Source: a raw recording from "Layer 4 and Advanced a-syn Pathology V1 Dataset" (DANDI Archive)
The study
Alpha-synuclein preformed fibrils, which seed Lewy-like aggregates, were injected into mouse primary visual cortex (V1). Neuronal calcium was then imaged in vivo to follow activity in layer 4 (3-6 months after injection) and, in another mouse line, at an advanced stage of pathology.

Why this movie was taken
It is one of many runs, visually stimulated or spontaneous, collected across mice and ages; nobody picked it for its content. It shows V1 of live Scnn1a-Cre:GCaMP8s mouse 1459, 3 months after injection; whether it received fibrils or was a control is not stated. The run is labelled DG, read as drifting gratings; stimulus times are not stored. Two-photon GCaMP8s, mainly in layer 4 excitatory neurons, brightens when they fire and does not label aggregates. Left: fluorescence, fixed contrast. Right: same field, dF/F above each pixel's 30th percentile, 0% (black) to +66% (white); fine speckle is noise, embossed edges are motion. Imaged at 10 Hz, 4 raw frames averaged per movie frame (0.4 s); 150 frames, 0-59.6 s, an excerpt (raw frames 70-669 of 1500). Rigidly aligned, smoothed and downsized; bleaching not corrected. Scale not recorded; orientation may be rotated or mirrored.

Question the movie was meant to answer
Which labelled neurons change in calcium signal during the run, when, and how are any changes distributed across cells and time?

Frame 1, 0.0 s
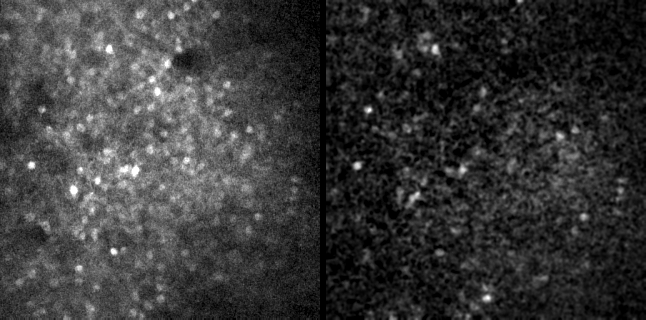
Layer 4 excitatory neurons of primary visual cortex fill this field, their labelled cell bodies scattered through a diffuse glow of dendrites and axons (neuropil). Layer 4 is a main target of visual thalamus: thalamic input depolarises these cells, recurrent excitation amplifies it and local inhibition restrains it. When they spike, calcium enters through voltage-gated channels and binds GCaMP8s, so brightening reports recent firing, although at 0.4 s per frame single spikes blur into bursts. In mouse V1, neurons with different orientation preferences are intermingled, so gratings should recruit dispersed subsets rather than patches. The wider study asks whether seeded alpha-synuclein disturbs this activity; this animal's treatment is unknown and aggregates are unlabelled, so pathology cannot be read here.

At the start the network is sparsely active. Perhaps a dozen somata stand clearly above their own baselines, widely spaced, while most labelled neurons stay near theirs. Resting brightness is a poor guide to firing: some bright somata are also elevated in dF/F, but others barely register, probably reflecting differences in expression, resting calcium or focal depth. The neuropil is only faintly and unevenly raised, with no sign of a population-wide burst. Dark, cell-free gaps are probably blood vessels.

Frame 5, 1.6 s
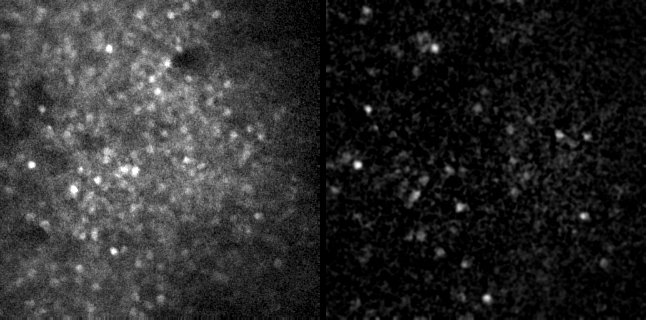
Different layer 4 neurons follow different time courses against a shared but weak signal. A persistent set, including two somata at one edge of the field and others scattered far apart, stays elevated throughout, most simply through repeated spiking, because GCaMP8s signals from a brief burst would largely fade within this interval. Others turn over: one central soma starts elevated and fades almost to baseline by 1.6 s, while a nearby neuron climbs from faint at 0.0 s to strong by 0.8-1.2 s and is still active. Such neighbours with opposite trends argue against one common drive setting all somatic activity.

The diffuse background is raised most on one side of the field through 1.2 s, by roughly 12% there and 4-6% elsewhere, then returns to its usual level everywhere by 1.6 s, while many active somata remain bright. This could be a drop in summed dendritic and axonal activity, but poorly labelled tissue falls by about as much, so a shared change in illumination or light absorption is an alternative. Without stimulus times, neither change can be assigned to a grating.

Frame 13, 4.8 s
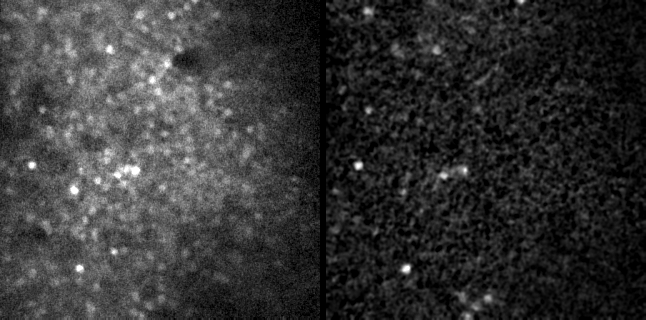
The layer 4 network thins out, then a different mix of neurons is recruited. Most somata active at 1.6-2.0 s, including the scattered set on the side with the weakening background, sink toward baseline by 3.2 s. Of the two persistent edge neurons, one fades to a weak signal while the other stays strongly elevated, so it probably keeps spiking through the lull.

Recruitment then resumes cell by cell. A previously weak soma in the lower field appears around 2.8 s and is strong by 4.4 s, when two close central neurons also begin rising, becoming clear at 4.8 s. A small lower group joins them, including a soma that was active earlier. These newcomers do not restore the earlier level: relative to their surroundings, about half as many cells are active at 4.0-4.8 s as at 1.6 s. The lull could be withdrawn visual drive, an inhibition-dominated phase, or a change in arousal; stimulus times would be needed to choose.

The whole field also dims by about 11% at 3.2 s and recovers, in the same proportion in densely and poorly labelled tissue, which makes the lull look deeper than it is. Fine structure stays sharp through the dimming, so a focal shift is unlikely; shared neuropil signal or a change in light level remains possible. At 4.8 s the tissue does move slightly, which probably explains the streak near the vessel.

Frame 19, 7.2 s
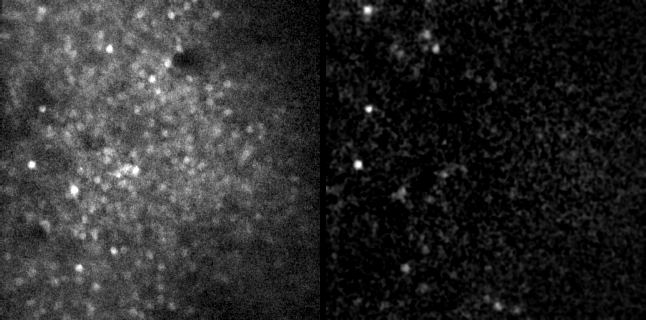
The layer 4 network changes its active membership again: the ensemble recruited by 4.8 s shuts down while a few neurons elsewhere become more active. The two close central neurons and the strong lower soma hold through 5.2 s, drop sharply by 5.6 s, and remain weak at 7.2 s, as expected if a short burst ended and calcium was cleared. The persistent edge neuron stays elevated throughout, so it probably keeps firing. Its near neighbour and a soma at the top edge dip at 5.6-6.0 s, then strengthen, both becoming strong by 7.2 s, when an upper pair is also clear.

Several separated cells dim together at 5.6 s, so a brief focal shift may exaggerate that drop, but the different outcomes afterwards favour real cell-specific changes. The background rises at 5.2 s, mostly in the poorly labelled side, then falls below its 4.8 s level by 6.8-7.2 s while some somata intensify. Broad neuropil signal and somatic recruitment are therefore not tightly coupled here.

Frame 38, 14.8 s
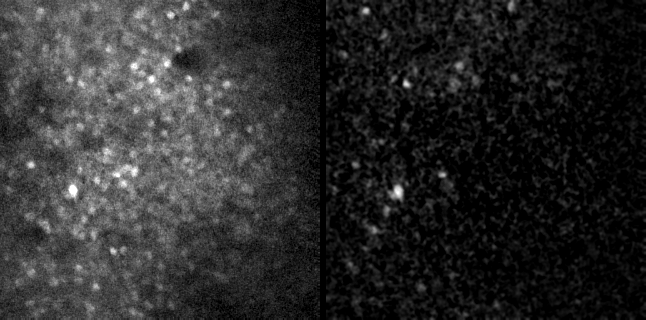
Layer 4 activity passes from one small set of neurons to another over several seconds, rather than switching off and on together. The two edge neurons stay strong through 8.4 s, then decline unequally: one is weaker by 9.6 s and near baseline by 14.8 s, the other declines mainly after 11.6 s and is faint by 14.8 s. This long decline exceeds the expected GCaMP8s decay, so their firing probably tapers. The upper pair has also faded by 9.6 s, whereas the top-edge soma only dips at 9.6 s and is strong again from 10.4 s, so it probably keeps firing through most of the interval.

Meanwhile, an upper soma that had been quiet rises within about a second and is strong by 11.6 s. A large, already bright soma builds from about 10.4 s and fluctuates at a strong level through 14.8 s, while a cell beside it gives a brief burst at 14.0-14.4 s. A central neuron, one of the pair active at 4.8 s, re-emerges by 11.2 s and stays elevated through 14.8 s, which suggests sustained spiking. Near the vessel, a few cells and their surrounding neuropil begin rising by 13.6-14.8 s. Changing visual input could shift recruitment, as could ongoing cortical dynamics. Background on the poorly labelled side rises at 8.4 s and is very low at 11.2 and 13.6 s, without matching these somata.

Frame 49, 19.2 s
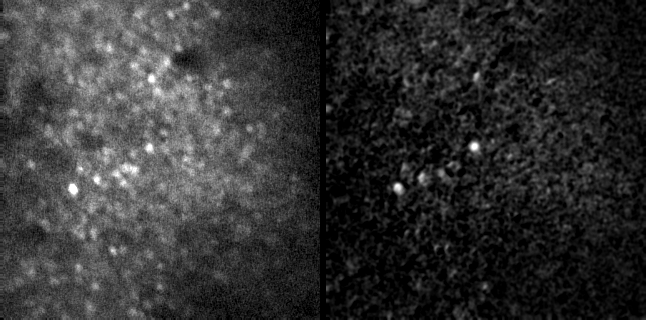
The layer 4 neurons near the vessel complete a burst of a few seconds while activity passes to other cells, so the rise that began by 14.8 s was the start of a real recruitment. One soma there jumps to a strong signal at 15.2 s, holds to about 17.2 s and decays to faint by 18.8 s; a more distant neuron beyond the vessel is active from 16.4 to 17.6 s. The lower central neuron that came on by 11.2 s stays strong until about 18.0 s and then weakens, so its firing probably lasted several seconds. Its neighbour, quiet at 16.8 s, switches on by 17.6 s and holds. The large bright soma stays elevated throughout, most likely by continued spiking. These staggered time courses fit differing inputs or tuning, but do not show that one cell drives the next.

At 19.2 s an isolated central soma becomes strong after starting to rise at 18.8 s, probably a fresh burst. Tissue displacement blurs this frame and raises the poorly labelled background, so the simultaneous dimming of other somata is not reliable evidence of silencing.

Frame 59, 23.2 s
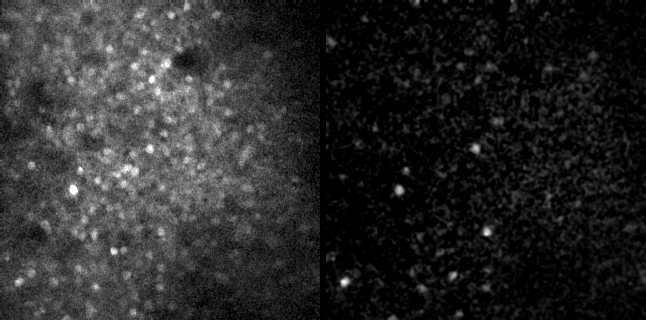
Layer 4 activity shifts toward a few scattered neurons in the lower field while earlier active cells wind down at different rates. The isolated central soma stays strong through 20.4 s, falls to about half by 21.2-21.6 s, then partly recovers around 22.8 s. GCaMP8s should largely clear after one short burst, so this neuron probably fires again at a lower rate. The large bright soma remains strong through 22.4 s and weakens only at 23.2 s.

Another soma toward the persistent-edge side is active at 20.8-21.6 s and fades by 22.4 s, fitting a brief burst. One lower neuron builds from modest at 21.2 s to strong by 22.0 s and holds, whereas a lower-corner soma jumps to strong between 22.4 and 23.2 s. Such staggered onsets argue against one synchronous volley. Once the tissue sharpens, the cell beside the large soma is clearly active again at 19.6 s and fades only from 20.0 s, so its dimming at 19.2 s was mostly displacement rather than silencing.

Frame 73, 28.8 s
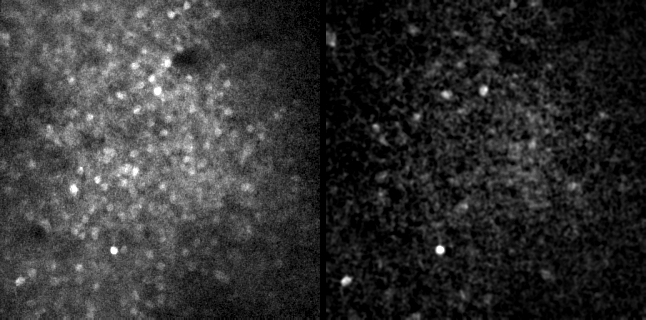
Layer 4 settles into its longest quiet stretch so far, then re-engages over about a second. The earlier ensemble winds down cell by cell: the large bright soma and the isolated central soma drop by 24.0 s and are near baseline by 25.2 s, so their sustained firing has probably stopped. The strong lower neuron fades more slowly, becoming faint by 26.0 s. A soma beside the lower vessel-like gap rises only briefly around 26.0 s. Relative to their surroundings, only about five cells are active from 24.4 to 28.0 s, against roughly ten on average before. The field also dims by 10-12% at 27.2-28.0 s, in proportion everywhere, so the near-blackout at the end is not a further loss of firing cells.

Recruitment is staggered. A lower soma rises first, visible at 28.0 s and strong at 28.4 s, the lower-corner neuron reactivates over the same steps, and two upper somata become strong only at 28.8 s. Background rises too, most clearly in the densely labelled tissue below the vessel. Shared input, such as a new visual stimulus or a spontaneous network transition, could reach such a sparse subset, but the cells do not start together. The tissue stays sharp throughout, so a focal shift is unlikely to explain either the dimming or these selective somatic jumps.

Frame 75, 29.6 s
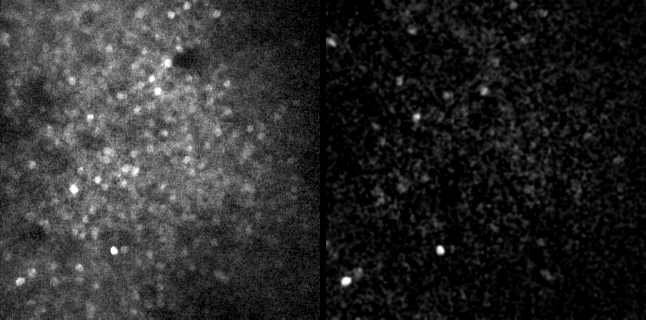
The recruitment around 28.8 s splits into brief and sustained responses, so these layer 4 neurons do not follow one common time course. The two upper somata hold through 29.2 s and are both clearly reduced by 29.6 s, as expected if short bursts ended and calcium was cleared. The strong lower soma stays bright and the lower-corner neuron intensifies, most likely through continued spiking. A soma on the persistent-edge side of the upper pair also builds from modest to strong, and fainter cells appear above it and beside the lower-corner neuron, so recruitment continues after the first onset.

Neuropil below the vessel remains raised at 29.2 s, then drops within 0.4 s. Transient shared input followed by inhibition or adaptation could explain this, but the fall extends into poorly labelled tissue while fine structure stays unchanged, so a general change in light level is another possibility and a focal shift is unlikely. The opposite somatic trends are cell-specific.

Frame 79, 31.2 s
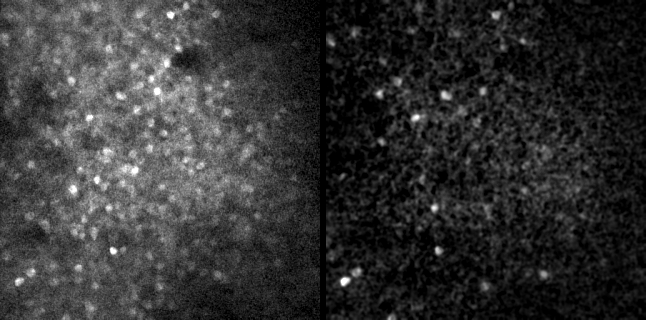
Layer 4 enters a second wave of recruitment about 2 s after the onset at 28.8 s, bringing back some of the same neurons and adding new ones. After activity ebbs at 30.0 s, both upper somata re-engage out of step: one peaks at 30.8 s and is already weaker at 31.2 s, while the other is still climbing. The soma on their persistent-edge side regains strength from 30.4 s, and a lower central neuron that was silent at 30.4 s is strong by 30.8 s. A few scattered cells also appear, including one in the lower field toward the poorly labelled side.

The lower-corner neuron stays strong throughout and the earlier strong lower soma weakens but remains elevated, so both probably keep spiking across the two waves. Renewed shared input that cells integrate differently would fit, as would recurrent reactivation. Neuropil rises alongside this wave from 30.4 s, although the rise reaches poorly labelled tissue, so focal movement may add to it.

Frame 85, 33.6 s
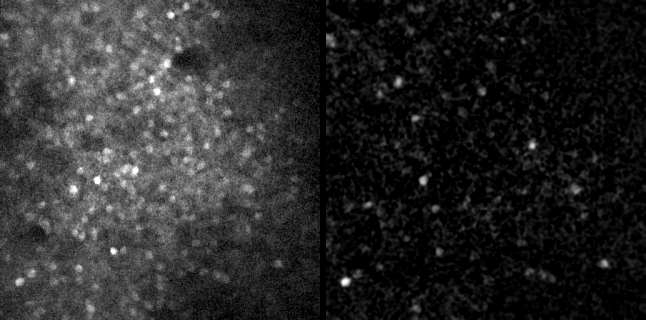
The second wave gives way to a third mix of layer 4 neurons, with new cells ramping up while the earlier ones decay. The upper soma that was still climbing at 31.2 s falls quickly and is faint by 32.0-32.4 s, and the lower central neuron loses much of its signal within 0.4 s, as expected after short bursts. The other upper soma, already past its peak, lingers instead at a modest level through 33.2 s, so it may keep firing weakly. The soma on their persistent-edge side also stays elevated, declining slowly. The lower-corner neuron stays strong throughout, most likely through continued spiking, while its neighbour fades.

A central soma climbs from modest at 31.2 s to strong by 32.8 s. Another, beyond the vessel, flickers at 31.6 s, sinks, then strengthens from 32.4 s; a lower neuron in poorly labelled tissue turns on by 32.0 s. These offset rises fit differing input or tuning better than one volley. The background rises broadly at 32.8-33.2 s and collapses at 33.6 s, including in poorly labelled tissue, yet several of these somata stay clear, so focal shift or diffuse neuropil cannot explain them.

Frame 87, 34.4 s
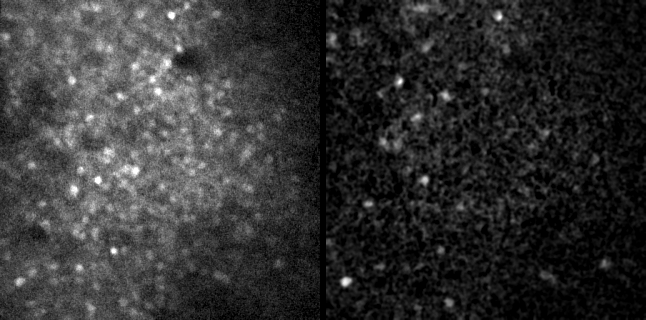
The third layer 4 ensemble is already being replaced as activity moves toward the more densely labelled upper field. A soma there, near baseline at 33.6 s, is strong at 34.0 s and still elevated at 34.4 s, while a top-edge neuron builds over both steps, so both have probably begun new bursts. Meanwhile the neuron beyond the vessel weakens at 34.0 s and is almost lost by 34.4 s, and the one in poorly labelled tissue also fades, as expected if their firing ended. The central soma and lower-corner neuron stay bright, most likely through continued spiking.

Neuropil rises broadly from 34.0 s, possibly through renewed shared input. However, the tissue blurs and somatic edges look displaced at 34.4 s, and the rise reaches poorly labelled areas, so motion contributes. It also makes a soma beside the central one, bright only at 34.0 s, hard to interpret: a very brief burst or cut short by a focal shift.

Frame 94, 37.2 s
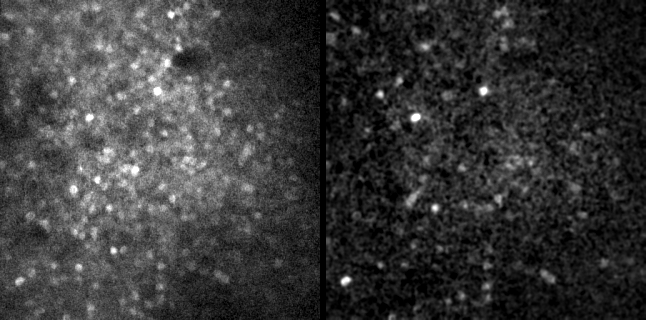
The layer 4 ensemble turns over again around one upper neuron that never really switches off. That soma, on the persistent-edge side of the upper pair, has stayed elevated since about 28.4 s; it is moderate at 34.4 s, strong by 34.8-36.0 s, dips but stays well above baseline at 36.4 s, then is as strong again by 36.8-37.2 s, so it probably fires continuously at a varying rate. A neuron below the vessel, one of the upper pair active at 28.8 s, shows only a modest signal from about 34.8 s, weakens at 36.4 s, then jumps to strong between 36.8 and 37.2 s, most simply a fresh burst. Meanwhile the central soma from the previous ensemble and the top-edge neuron decline by 35.2 s, so their firing has probably ended. The lower central neuron that burst at 30.8 s rises again from 35.2 s and holds, while the lower-corner neuron remains strong.

The background falls slightly at 36.4 s and rises at 36.8 s, but fine structure is unchanged, so a focal shift is an unlikely cause of the dips. Patchy neuropil signal and an elongated streak at 37.2 s could be active processes or slight tissue displacement.

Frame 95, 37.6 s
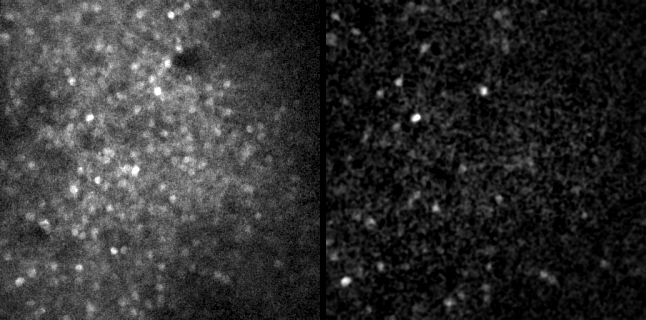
The layer 4 network loses its diffuse activity while two neurons hold a strong somatic signal. The persistently elevated upper neuron stays near its peak at 37.6 s, so it is probably still firing. The neuron below the vessel dims only modestly after its jump, which fits either early decay of a short burst or slower continued spiking; one step cannot separate them. The lower-corner neuron also remains strong, while the lower central neuron weakens clearly.

Two close neurons above the upper soma diverge: one weakens as its neighbour holds or slightly strengthens, which a uniform change would not easily produce.

Neuropil fades across most of the field, including the patchy central signal and most of the elongated streak. Summed dendritic and axonal activity may have ended, but poorly labelled tissue darkens in proportion while fine structure stays the same, so a general change in light level is an alternative and a focal shift is not needed. A soma-like signal appearing beside the lower dark gap is probably a fresh burst beginning.

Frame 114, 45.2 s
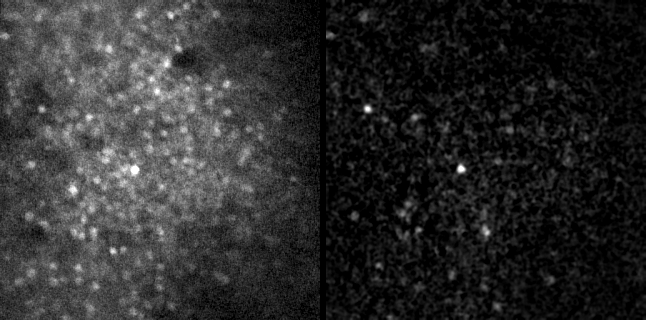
Layer 4 activity moves toward the lower field, ebbs into another brief lull, then resumes in a few cells. The neuron below the vessel is near baseline by 38.4-38.8 s, favouring a short burst over the slower firing considered at 37.6 s. The upper neuron stays strong through 40.0 s, then declines gradually and is still above baseline at 44.0 s, so its firing probably tapers after more than ten seconds. The lower-corner neuron drops almost to baseline by 38.4 s but is strong again at 39.6-41.6 s, so it fires in separate episodes rather than continuously. A soma beside the lower dark gap is strong from 38.4 to 40.0 s, and another lower neuron is strong from 40.0 to 42.0 s.

Tissue motion blurs 41.6 and 42.8 s, but fewer cells are active once the image steadies at 43.2-43.6 s. A bright central soma then rises from modest at 44.0 s to strong by 44.4 s, and an upper soma, the fading one of the two edge neurons that were active in the first seconds, switches on by 44.8 s, probably both new bursts. Neuropil rises regionally at 38.8 s and is low at 44.0 s; reduced shared drive could contribute.

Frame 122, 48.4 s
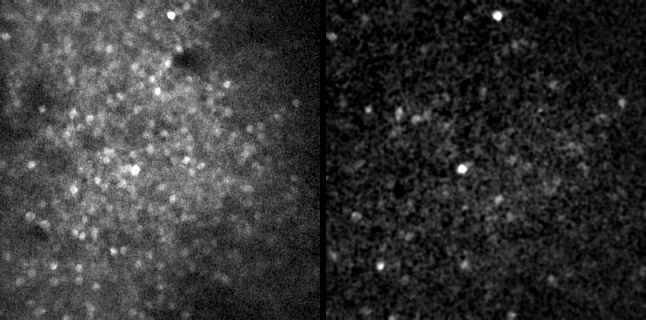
Layer 4 activity builds in a few separate neurons after the lull, each on its own time course. The upper soma that switched on by 44.8 s peaks at 45.6 s, then falls by about half at 46.0-46.4 s and settles at a lower level through 48.4 s, so after a burst it probably keeps firing weakly. The bright central soma dips only partly at 46.0-46.4 s and is back to full strength by 46.8 s, remaining strong to 48.4 s; its signal never nears baseline, so it probably keeps spiking with at most a brief slackening. The tissue is sharp at 46.4 s, so a focal shift does not explain the shared dip.

Meanwhile, a top-edge neuron appears at 46.4 s and is strong by 47.2-48.4 s, most simply through accumulating spikes rather than one brief event. The lower soma that was strong at 40-42 s jumps back to a strong signal at 48.4 s, and a modest signal appears in poorly labelled tissue by 48.0 s. Neuropil is patchily raised from 46.8 s, possibly renewed shared input.

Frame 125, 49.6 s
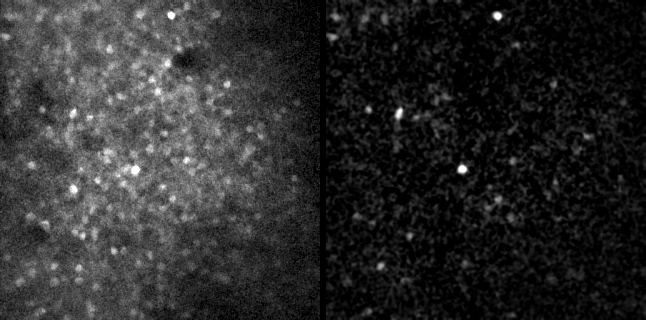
Layer 4 holds two neurons in sustained activity while other responses come and go around them. The bright central soma and the top-edge neuron stay strong through 49.6 s, longer than one short burst should persist, so both are probably still spiking. A third soma, in the labelled tissue away from the poorly labelled side, jumps from modest at 48.4 s to strong at 48.8 s and holds, weakening little if at all by 49.6 s, which suggests a fresh burst with some continued firing. The lower soma that had just jumped weakens by 49.2-49.6 s but is still clearly elevated, so its firing has slowed rather than ended. In poorly labelled tissue the modest signal fades gradually from 48.8 s while a different soma there flashes at 48.8-49.2 s, so that side also has its own brief responses.

Background rises toward the poorly labelled side at 48.8 s and drops widely by 49.6 s, with fine structure unchanged, so falling neuropil activity or a general change in light level fits better than a focal shift. A few cells near one upper corner appear faintly at 49.2 s and persist through that drop, which suggests weak local recruitment.

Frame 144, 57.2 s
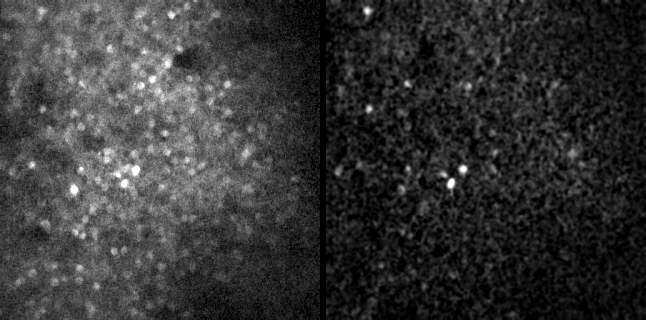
Layer 4 activity narrows onto one persistent central neuron, then spreads to two of its close neighbours. The top-edge neuron drops by 50.4 s and the third soma declines more gradually, faint by 52.4-53.6 s, so their firing has probably ended; the lower soma, still active at 50.0-51.6 s, also winds down. The central soma stays strong almost throughout. It looks dimmer at 54.8 s, but the whole field is then 6-8% darker and its signal relative to its surroundings barely changes, so there is no good evidence of a pause and continued spiking is most likely.

One neighbour is active at 53.2-54.0 s, nearly vanishes at 54.8 s and returns by 56.8 s. The other emerges at 55.2 s and is the strongest of the three by 57.2 s, most simply a fresh burst. Shared input or recurrent excitation could link these cells, but their offset onsets do not establish either. Away from this group, the edge neuron that peaked at 45.6 s strengthens again to a second peak at 53.2-54.4 s, an upper-corner soma is elevated from 53.2 s and strong by 55.6-57.2 s, and brief bursts occur in poorly labelled tissue at 52.8-53.6 s and beside the lower gap at 54.4 s.

Background rises almost everywhere at 56.8-57.2 s, including poorly labelled tissue. Fine structure stays the same, so shared neuropil signal or a general change in light level is more likely than focal movement.

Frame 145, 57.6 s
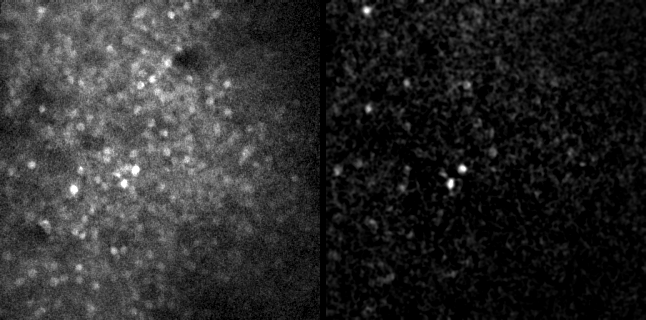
The layer 4 network loses most of its diffuse signal while the same few neurons stay active, so nothing new is clearly recruited in this 0.4 s. The persistent central soma and its strongest neighbour remain bright at 57.6 s. Both are probably still spiking or only starting to clear calcium; one step cannot tell. The third, weaker member of the group fades from modest to faint, as expected if its brief firing ended. The upper-corner soma also holds, and a faint soma beyond the central group persists, too weak to call a burst.

Neuropil darkens across the field, and a diffuse signal toward the poorly labelled side weakens with it. The background rise at 57.2 s was therefore brief. Because poorly labelled tissue falls too while fine structure stays unchanged, it could be a short pulse of summed dendritic and axonal activity or a general change in light level; a focal shift is not needed. That the strong somata barely change supports genuine cell-specific activity.

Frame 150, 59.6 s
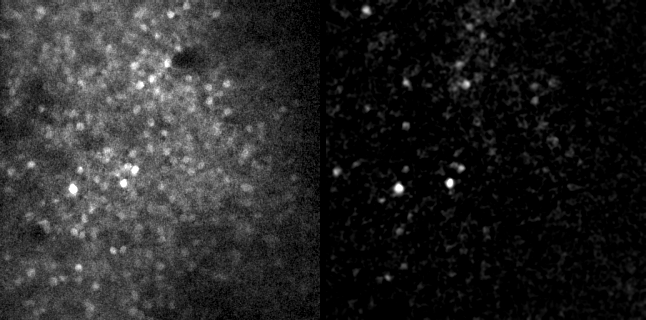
The layer 4 ensemble changes membership once more as the excerpt ends. One of the two strong central neurons drops by 58.0 s and stays modest, as expected if its firing slowed or stopped, while the other stays bright throughout and so probably keeps spiking. A large soma with high resting brightness, at the position of the one elevated from about 11 to 23 s, is near baseline at 58.0 s, weak at 58.4 s and strong from 58.8 to 59.6 s, most simply a renewed episode of firing. A smaller neighbour appears at 58.4 s but fades as the large soma climbs, so their activity is not locked together.

Nearer the vessel, patchy neuropil rises from 58.8 s and one soma stands out by 59.6 s, which suggests weak local recruitment. The wider background has fallen by then, so a general focal shift does not easily explain it. Across the excerpt, activity remains sparse, staggered and recurrent in some cells; without stimulus times, its drive stays unresolved.

